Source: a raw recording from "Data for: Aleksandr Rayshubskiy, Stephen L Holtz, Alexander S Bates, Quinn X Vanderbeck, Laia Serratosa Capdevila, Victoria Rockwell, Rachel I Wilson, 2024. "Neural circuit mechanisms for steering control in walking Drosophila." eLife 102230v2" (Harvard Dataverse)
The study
The authors study neural circuits for steering in walking Drosophila. This deposit holds 177 two-photon trials of the central complex, from four experimental and four control flies. The collection was apparently made to test how puffs meant to activate P-EN1 neurons, through the ATP-gated channel P2X2, affect E-PG compass neurons. This purpose is inferred from file names.

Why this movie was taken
It is one control trial, with P2X2 but no P-EN1 driver (inferred), in a living fly inferred to be tethered on a ball. Top: green is inferred GCaMP6f in E-PG neurons (60D05), magenta a red detector of unknown source. Bottom: green dF/F of the same field, black-red-yellow-white for 0 to 1.0; F is each pixel's 20th percentile. The neuropil is not named. 250 frames, 0.2421 s each, cover 0 to 60.5 s. Inferred puffs: 4.0, 8.9, 18.7, 27.2, 40.6, 49.2 s; substance (presumably ATP), dose and site are unrecorded. Each frame averages 3 volumes of 16 planes, so depths overlap; smoothed, no motion correction, so brain movement can change dF/F. Scale unknown; walking not shown. It was not chosen for its content and may be uneventful.

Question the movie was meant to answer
Without a P-EN1 driver, does the green signal change over the trial, where, and with any relation to the puff times?

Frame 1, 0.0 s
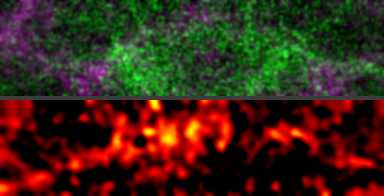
E-PG neurons are the fly's compass cells. Other work shows that their dendrites tile the ring-shaped ellipsoid body and their axons reach the protocerebral bridge, with recurrent excitation and broad inhibition holding one localized bump of activity that encodes heading. P-EN1 neurons carry turning signals from the bridge back to the ellipsoid body, pushing the bump around as the fly rotates. ATP puffs onto P2X2-expressing P-EN1 cells should therefore displace the bump. This fly apparently lacks the P-EN1 driver, so P2X2 should not be expressed there, and the trial tests whether the puff alone, through pressure, brain movement or ATP acting on other cells, alters E-PG calcium.

Before the first inferred puff, E-PG neurites give diffuse GCaMP fluorescence, strongest in two lobes joined by a dimmer arch. That paired shape could be the bridge or part of the ellipsoid body; I cannot decide. Calcium appears elevated in patches from one lobe toward the midline, with a weaker streak along the other lobe's rim. The patches may be ongoing compass activity, but scattered signal elsewhere shows high noise, and the streak could be tissue displacement. A single frame cannot establish a heading bump.

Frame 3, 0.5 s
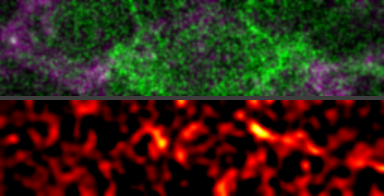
The E-PG population loses its broad elevation between one lobe and the midline within a quarter second, while the streak along the opposite lobe's outer rim persists and is brightest at 0.5 s. One reading is that calcium fell on one side and rose on the other, as when a heading bump shifts. The drop, however, is fast for GCaMP6f, whose signal usually outlasts the calcium by a few hundred milliseconds in neurons.

Brain movement probably explains at least part of it. Thin E-PG processes entering both lobes now stand out, and a bright spot has appeared in the red-channel tissue beside them, which calcium in E-PG cells would not produce. The rim streak follows one of these processes, so a small shift bringing the neurite into place could raise its dF/F without more calcium. The first frame's patches are therefore weaker evidence for compass activity than I suggested. All this precedes the first inferred puff, so it sets the baseline variability.

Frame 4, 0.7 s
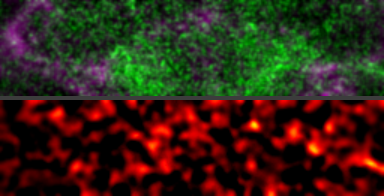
The E-PG population shows no organised calcium change here, and the rim activity beside one lobe fails to hold together. At 0.5 s the streak followed a thin process into that lobe; by 0.7 s it has broken into a few separate spots, while both lobes keep their diffuse GCaMP fluorescence. A heading bump would be expected to persist or slide to neighbouring E-PG cells, and neither is visible.

Tissue movement remains the better explanation. The thin processes entering both lobes have faded in the raw GCaMP signal, and the bright red-channel spot has gone as the tissue around it changed outline. These neurites probably slipped partly out of the imaged depth, lowering dF/F without a fall in calcium. A short streak along a process lateral to the same lobe persists and has lengthened, perhaps for the same reason. No inferred puff has occurred, so this is still baseline variability.

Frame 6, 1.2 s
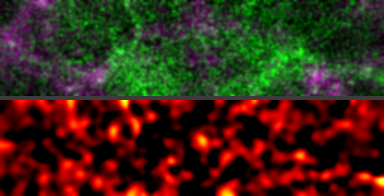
The E-PG population still shows no coherent calcium bump. Most of the small dF/F peaks over the lobes and the tissue between them do not last from one frame to the next, as expected of noise, while both lobes keep their diffuse GCaMP fluorescence.

What does persist follows thin processes. Neurites above both lobes reappear at 1.0 s, and by 1.2 s only one stays distinct, with raised dF/F along part of it. The process lateral to the other lobe still carries its streak, now displaced slightly, and red-channel tissue on both sides appears to shift in a similar direction. Calcium entry would not move the red-marked tissue, so the brain is probably drifting or pulsing by a small amount, perhaps from the fly's own movements, carrying bright neurites across pixels whose baseline was dim. Some real calcium in these neurites cannot be excluded. With the first inferred puff almost three seconds away, none of this is a puff response.

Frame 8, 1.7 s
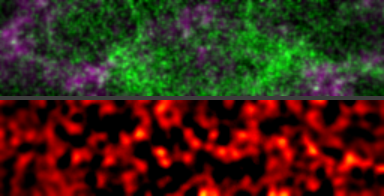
The E-PG population still forms no heading bump. The strongest focus, between the lobes at 1.2 s, has vanished by 1.5 s, and the dF/F peaks at 1.7 s mostly lie elsewhere. GCaMP6f decay normally takes several hundred milliseconds in neurons, so such brief, isolated peaks fit noise or movement better than E-PG firing. Diffuse GCaMP fluorescence stays in both lobes.

The thin processes again carry the more organised changes. The neurite above one lobe is sharp at 1.5 s with a dF/F streak along it, then loses most of that streak by 1.7 s. A second streak lies over the other lobe's process at 1.5 s, yet that process is most distinct at 1.7 s, after the streak has weakened, so movement alone does not neatly explain it. The lateral process remains the steadiest, and its streak shifts together with the raw neurite, which favours displacement. This is still pre-puff baseline.

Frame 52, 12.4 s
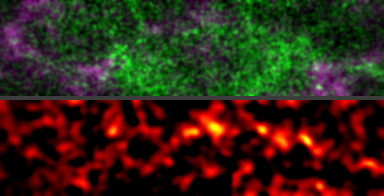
E-PG neurons produce two clear calcium episodes in this interval. Both lie at the cropped lower edge, between the midline and the base of the lobe beside the lateral process. GCaMP there rises by about 50% from 5.1 to 6.6 s and by about 45% from 9.5 to 10.9 s. The tissue barely shifts during either, and the red channel does not brighten with them, so local E-PG activity explains them better than movement. In other work the E-PG bump spans about 100° of the ellipsoid body ring [PMC5440168]; these patches could be such a bump crossing a partly cropped ring.

The rises begin about 1.1 and 0.5 s after the first two inferred puffs. Two coincidences cannot separate a response from ongoing compass activity, and the opposite lobe is already weakly elevated from 3.2 s, before the first puff, fading as the first base patch brightens.

By 11.2 s dF/F is scattered again. At 12.4 s a row of foci follows the upper margin of the lobe beside the lateral process, but the tissue is then near one extreme of its back-and-forth shift. The neuropil edge has probably moved over dimmer pixels.

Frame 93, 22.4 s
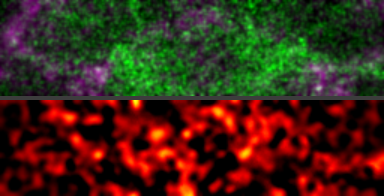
E-PG neurons twice raise calcium at the base of the lobe beside the lateral process. From 14.3 to 15.3 s GCaMP there climbs by about 80%, more than 5 s after the last inferred puff, so this activity needs no puff. The second episode, 19.7–20.7 s and about 55%, begins about 1 s after the third puff.

This second patch moves. It is strongest on the side of the lateral process at 20.2 s, spans the midline as a curved band at 20.7 s, and by 20.9 s has left its starting place, with only a remnant beneath the opposite lobe. The tissue shifts little meanwhile and the red channel does not follow, so activity passing between neighbouring E-PG cells, as a heading bump does, explains the fast local loss better than neuropil slipping in and out of view. The curved path fits the lower part of the ellipsoid body ring, though the neuropil remains unproven.

The opposite lobe brightens as a whole at 21.9 s for a single frame, just after a large tissue shift, so this could be the bump's arrival or movement. By 22.4 s dF/F is scattered again.

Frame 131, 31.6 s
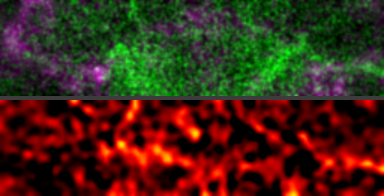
E-PG neurons give their clearest bump-like behaviour so far. Calcium at the base beside the lateral process rises from 23.1 s and peaks about 55% above baseline at 23.6 s. It then fades as the patch crosses the midline, and the opposite lobe peaks at about 40% at 24.3–24.5 s. Activity handed from one group of E-PG cells to the next within about 0.7 s is what a turning compass would produce. It starts more than 4 s after the third puff and ends before the fourth, so no puff is needed.

The base lights up again from 27.7 to 29.6 s, reaching about 60%, and drifts slightly away from the opposite lobe, the reverse direction. This rise begins about half a second after the fourth puff. A puff effect is possible, but similar rises occur without one. It persists while the tissue shifts both ways, so movement alone does not explain it.

The later changes are small. The opposite lobe's medial part brightens by about a quarter at 31.3 s and leaves a thin band at 31.6 s. The lateral process peaks at 30.4 s as the tissue shifts, which fits displacement of a thin neurite.

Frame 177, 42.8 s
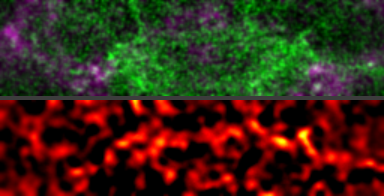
E-PG activity now appears mainly in the lobe opposite the lateral process. After a brief rise at 32.3–32.6 s, that lobe jumps by more than half at 34.0 s and fades over about 1 s. The tissue is nearly still and the red channel does not brighten to match, so this is probably calcium. Its sudden arrival suggests a bump that jumped, or entered from neuropil outside the field. A weaker rise follows in the same lobe near 37.3 s, then the base beside the lateral process brightens by about 40% from 38.4 to 39.8 s. This last episode begins 2 s before the fifth puff.

The puff at 40.6 s is followed by no base episode through 42.8 s, including the first half second. The opposite lobe shows only small, unstable elevations at 41–42.5 s, weaker than its earlier ones. The puff therefore does not reliably drive E-PG cells.

The other lobe's upper neurite, outer rim and lateral process gain and lose streaks, as they did before any puff. At 42.8 s an arch follows both lobes' upper margin while much of their interior is dark. The neuropil edge has probably shifted over dimmer pixels.

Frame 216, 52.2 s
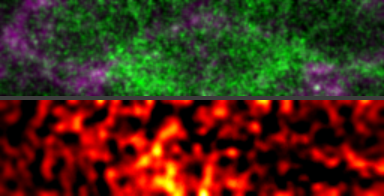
E-PG activity keeps moving between the base beside the lateral process and the opposite lobe, with no fixed relation to the puffs. The base brightens by up to 45% from 43.2 to 44.5 s, starting about 2.6 s after the fifth puff. The opposite lobe follows with a smaller rise at 47.4–47.9 s.

The strongest episode of this interval returns to the base at 48.8 s, peaks about 60% above baseline, and stays high until 49.8 s. It begins about half a second before the sixth puff at 49.2 s, so the puff cannot have started it. The patch slides toward the midline as it fades by 50.6 s, while the tissue shifts both ways, which fits a travelling bump better than displacement. No sustained, population-wide rise follows the puff, as expected in a fly without P2X2 in P-EN1 cells.

At 52.2 s the medial base of the opposite lobe brightens by about a third in raw GCaMP and dF/F, after being dark at 51.5–51.8 s. This may be the start of another E-PG episode, though one frame cannot show its course.

The lateral process keeps gaining and losing its streak, as it did before any puff.

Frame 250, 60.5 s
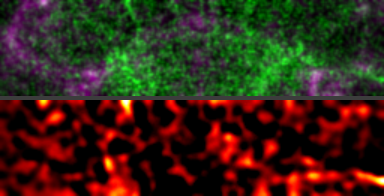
E-PG neurons show two more strong episodes at the base beside the lateral process, both without a fresh puff. The first peaks at 53.2 s, nearly 80% above baseline. As it falls, the opposite lobe stays elevated by a quarter or so until 54.4 s, consistent with a bump passing across the midline.

The second holds at about 50–60% from 57.8 to 59.3 s, drifting slightly away from the opposite lobe. It persists while the tissue swings from one extreme of its displacement to the other, so movement cannot easily create it. Its loss, more than halved by 59.5 s and near baseline by 59.8 s, is fast but compatible with GCaMP6f, whose signal halves in roughly 0.3 s in hippocampal neurons [PMC5138832].

The opposite lobe's base brightens weakly at 60.3–60.5 s, but I cannot link the two as one travelling bump. The upper neurite sharpens at 60.5 s with its own streak as the tissue shifts again.

Over the trial, E-PG calcium rises 11 times at this base and less often in the opposite lobe. Localized, moving and recurrent, this activity resembles an ongoing compass bump seen through a cropped field.

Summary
E-PG neurons are compass cells. In other work, recurrent excitation and broad inhibition hold one bump of E-PG calcium that encodes heading, and P-EN neurons push it as the fly turns [PMC5440168]. Without a P-EN1 driver (inferred), P2X2 should be absent and ATP should not engage this pathway. E-PG calcium is nevertheless active here. It rises 11 times between the midline and the base of the lobe beside the lateral process, by about 40–80% and usually for around 1 s, with starts typically about 5 s apart. The opposite lobe has fewer episodes, strongest at 34.0–35.0 s. In several, the patch moves: at 20.2–20.9 s it crosses the midline, and at 23.6–24.5 s the base fades as the opposite lobe peaks. Brain movement is real but separate. It makes the thin neurites flicker about every 1.7 s, whereas the base rises track it poorly and have no matching red-channel change. In-plane movement alone would alter the base by only about 2%; depth shifts are not fully excluded. A bump circling a partly cropped ellipsoid body is the likeliest reading, but neither the neuropil nor heading is established.

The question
Yes, the green signal changes, mainly at that base and in the opposite lobe. The relation to the puffs is weak and unproven. Base episodes begin about 1.1, 0.5, 0.9 and 0.4 s after the first four puffs. The fifth is followed by none for about 2.5 s, and the episode around the sixth starts half a second before it. Seven of the 11 episodes have no puff in the 2.4 s before they start. Randomly shifted puff times match episodes this well in roughly 7–8% of cases, so chance overlap with ongoing activity remains plausible. No sustained, population-wide rise follows any puff. However, no base episode precedes the first puff, and one trial with uncertain puff times cannot exclude a small influence.

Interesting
First, the base-to-lobe handover at 23.6–24.5 s occurs without a puff and looks like a compass bump moving with a turn (fairly confident it is activity, less so that it is heading). Two other control flies imaged the same way also show strong patches that wander or switch sides without consistent puff timing. Ball rotation recorded alongside would test whether the patch follows heading.

Second, the base goes quiet for several seconds between most episodes, often with neither lobe bright. The bump may then lie in the cropped lower part of the ring (moderate confidence), or its amplitude may fall. A taller, deeper field with a neuropil marker would show which.

Third, the lateral process flickers between two positions about every 1.5–1.7 s, already before any puff, in step with displacement of the red-marked tissue. Rhythmic body or brain movement is very likely; its true rate may be faster than the sampling reveals. Faster imaging with video of the legs, proboscis and abdomen would identify its source.

